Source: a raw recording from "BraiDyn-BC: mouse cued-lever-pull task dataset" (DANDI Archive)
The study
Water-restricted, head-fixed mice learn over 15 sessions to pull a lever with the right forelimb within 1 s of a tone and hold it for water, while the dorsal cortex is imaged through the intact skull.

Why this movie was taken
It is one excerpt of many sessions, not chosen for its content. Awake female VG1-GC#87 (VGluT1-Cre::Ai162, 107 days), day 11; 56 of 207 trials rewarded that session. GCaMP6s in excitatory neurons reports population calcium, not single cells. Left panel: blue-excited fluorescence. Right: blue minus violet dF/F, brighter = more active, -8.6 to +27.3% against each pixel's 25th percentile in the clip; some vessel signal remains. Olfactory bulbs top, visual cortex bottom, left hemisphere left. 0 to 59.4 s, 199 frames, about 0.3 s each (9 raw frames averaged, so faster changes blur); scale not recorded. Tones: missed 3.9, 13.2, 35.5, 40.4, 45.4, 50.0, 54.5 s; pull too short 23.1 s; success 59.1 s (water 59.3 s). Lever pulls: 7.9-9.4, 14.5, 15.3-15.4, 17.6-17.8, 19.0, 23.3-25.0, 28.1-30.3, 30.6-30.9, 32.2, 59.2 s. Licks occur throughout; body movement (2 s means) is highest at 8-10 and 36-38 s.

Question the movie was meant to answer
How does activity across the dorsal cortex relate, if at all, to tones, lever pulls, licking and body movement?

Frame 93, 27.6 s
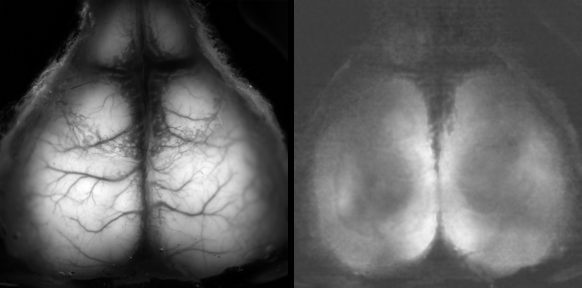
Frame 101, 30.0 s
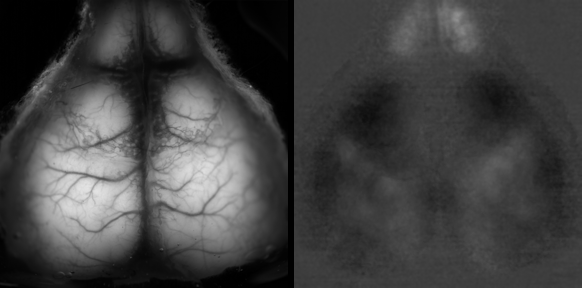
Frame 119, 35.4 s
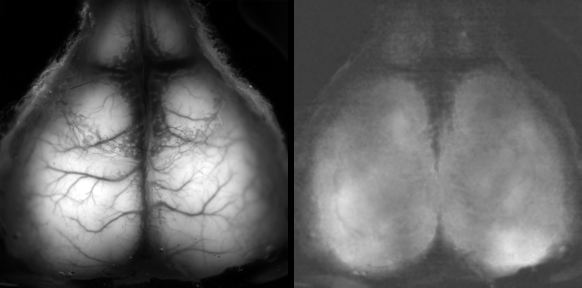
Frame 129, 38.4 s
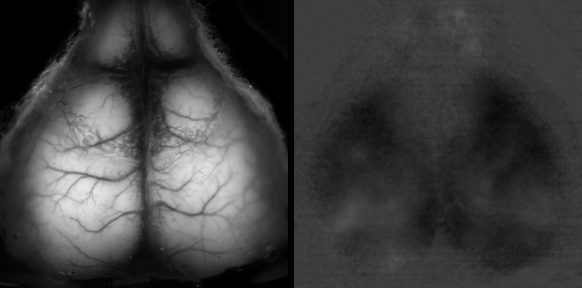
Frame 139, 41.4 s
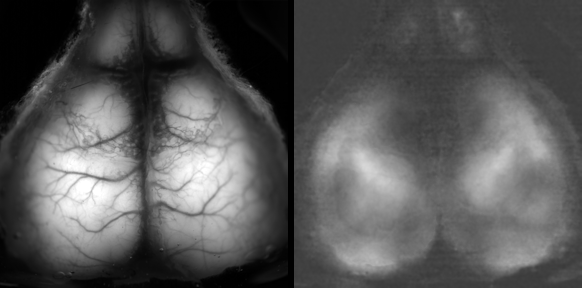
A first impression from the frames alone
Front-led recovery from troughs recurs, with limb cortex last, without a pull or lick to start it. Seen: at 27.0-27.6, 44.1, 52.5 and 57.6-58.8 s frontal and midline cortex are active while limb cortex is still low; the notes place the start in frontal or lateral cortex. The 26.4-27.6 s run occurs while the mouse is almost still. Established: slow waves of awake cortical activity and arousal-linked sequences are known, so a travelling pattern is not new in itself. Inference: the repeated area order over about half a second to one second suggests a state transition or unrecorded whisking that sometimes leads into licking, rather than a response to the task.

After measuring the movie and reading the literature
Front-of-brain activity ramps before mouse licks or pulls
In one clip of a head-fixed mouse, all eight slow front-first rises of cortical activity were followed within 1.35 seconds by a lick or lever pull, so they look like build-up to an action rather than a free-running brain wave, although whisker or face movement was not recorded in the excerpt.

What limits this first: the excerpt has no face or whisker video, so the cause is untested, and one direct test went against the action account in this clip. When the frontal-minus-limb balance is used alone, without first picking a trough, it predicts action no better than chance (6 of 12, 5.5 expected).

What is seen: the cortex alternates between troughs and broad activations, and many activations begin frontally while limb cortex is dark. M2 precedes limb cortex in 16 of 19 rises. In eight the lead exceeds half a second, running through frontal, barrel and retrosplenial to limb and visual cortex together. The order is in the uncorrected blue signal, in both hemispheres and after moving the regions. Frame averaging cannot create leads over half a second, though the typical 0.24 s lead is below one frame. Visual cortex is last as often as limb cortex, and the start site varies between anterolateral and medial frontal cortex. M2 also falls first in 16 of 18 peaks, and deconvolution cuts the whole-trace lag from 0.6 to 0.2 s: part of this is response duration and slow calcium decay.

The reading 'without a pull or lick to start it' is literally right but incomplete. All eight long rises are followed by a lick or pull within 1.35 s (3.3 expected): a lick in all eight, a pull in three. This holds for lead cuts of 0.3 to 0.6 s. Short-lead rises instead tend to follow an action (7 of 11). Limb timing is tied more tightly to action than M2 timing in five of five awake clips, one with only four rises. The inference is build-up to a self-initiated lick or pull: preparation, or face and paw movement before sensor contact. The early barrel signal favours some movement, and the source paper notes forepaws and nose moving before pulls.

How far it goes: M2 leads in three of four other awake clips and not in mouse #125; an anaesthetised mouse shows no lead. Long rises precede action in 9 of 14 in the four other clips (4.6 expected, p = 0.012), but this is 6 of 7 in the same mouse and 3 of 7 in the two others (p = 0.24), so it is established only for mouse #87. The trough-free test passes pooled over those clips (26 of 48, 16.1 expected). About half of actions, 33 of 67, had a clear frontal bias beforehand.

The nearest opened paper, PMC9671502, already reports cortex-wide activity before self-initiated pulls and licks; the source paper's Fig. 7 maps one session around pulls (caption). What may be new is only the area order and the looser tie of M2 to the action. This is a real, ordinary instance of a known kind.

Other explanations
1. Early unrecorded whisking, nose or paw movement leading into the lick (about 45%, contained in the broad account). For: early barrel activity; source paper reports forepaws and nose moving before pull onset. Against: load sensor 0.1 at 26-28 s, but it need not register whisking. Cannot be decided here.
2. Autonomous awake slow wave or arousal transition (20%). For: failed trough-free test in the main clip; 5 of 14 long rises elsewhere have no action within 1.35 s; variable start site. Against: 8/8 coupling in the main clip.
3. GCaMP6s decay from the last movement delaying limb cortex (10% as whole cause, likely a part). For: lag 0.6 to 0.2 s with deconvolution; M2 falls first too. Against: limb stays low for about 1 s after M2 rises at 57.6-58.8 s.
4. Haemodynamic over-correction (<5%). Against: same order in blue-only signal.
5. Tone response (<5%). Against: no tone between trough and half-rise in 8 of 8 long rises.

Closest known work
PMC9671502 (Mitelut 2022; passages opened), the nearest: wide-field calcium in self-initiated lever-pulling mice; signals in several areas including motor and limb cortex change seconds before pulls, with a negative phase first; licks and paw movements are similarly predictable; visual cortex decodes latest. Differs: limb cortex was the most informative area, and the passages read give no frontal-first, limb-late order.
PMC10120783 (passages opened): global preparatory changes before spontaneous locomotion, M2 singled out; different behaviour, mainly connectivity.
PMC8285666 (abstract only): whisker-cued delayed licking, secondary whisker motor cortex excited.
PMC5196025 (abstract only): whisker motor cortex at movement initiation.
Left as possibly new: only the area order and the tighter locking of limb than M2 to action.

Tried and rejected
Clipping, duplicate frames, blood-flow correction, ROI placement and single-hemisphere effects do not create the order. Cued versus uncued lead length: no difference (p = 0.56; rough cue label, rises not independent). The first limb-locking measure selected on limb timing and so was circular; it was replaced by selection on the global rise. Pre-action frontal index: z 3.1 main, 2.4 day 15, but only 1.7, 1.5 and 0.8 in day 4, #66 and #125. Dropped: 'limb last' and a fixed start site.
Processing: the 9-frame (0.3 s) average blurs leads shorter than a frame, so the 0.24 s median lead is near the limit, but it cannot make leads over 0.5 s. The dorsal wide-field view mixes depths and spread. Clips are 1-minute excerpts, about 0.03 of a session, and could be atypical. ROIs were hand-placed, not atlas-based. Many tests were run without multiple-comparison correction.

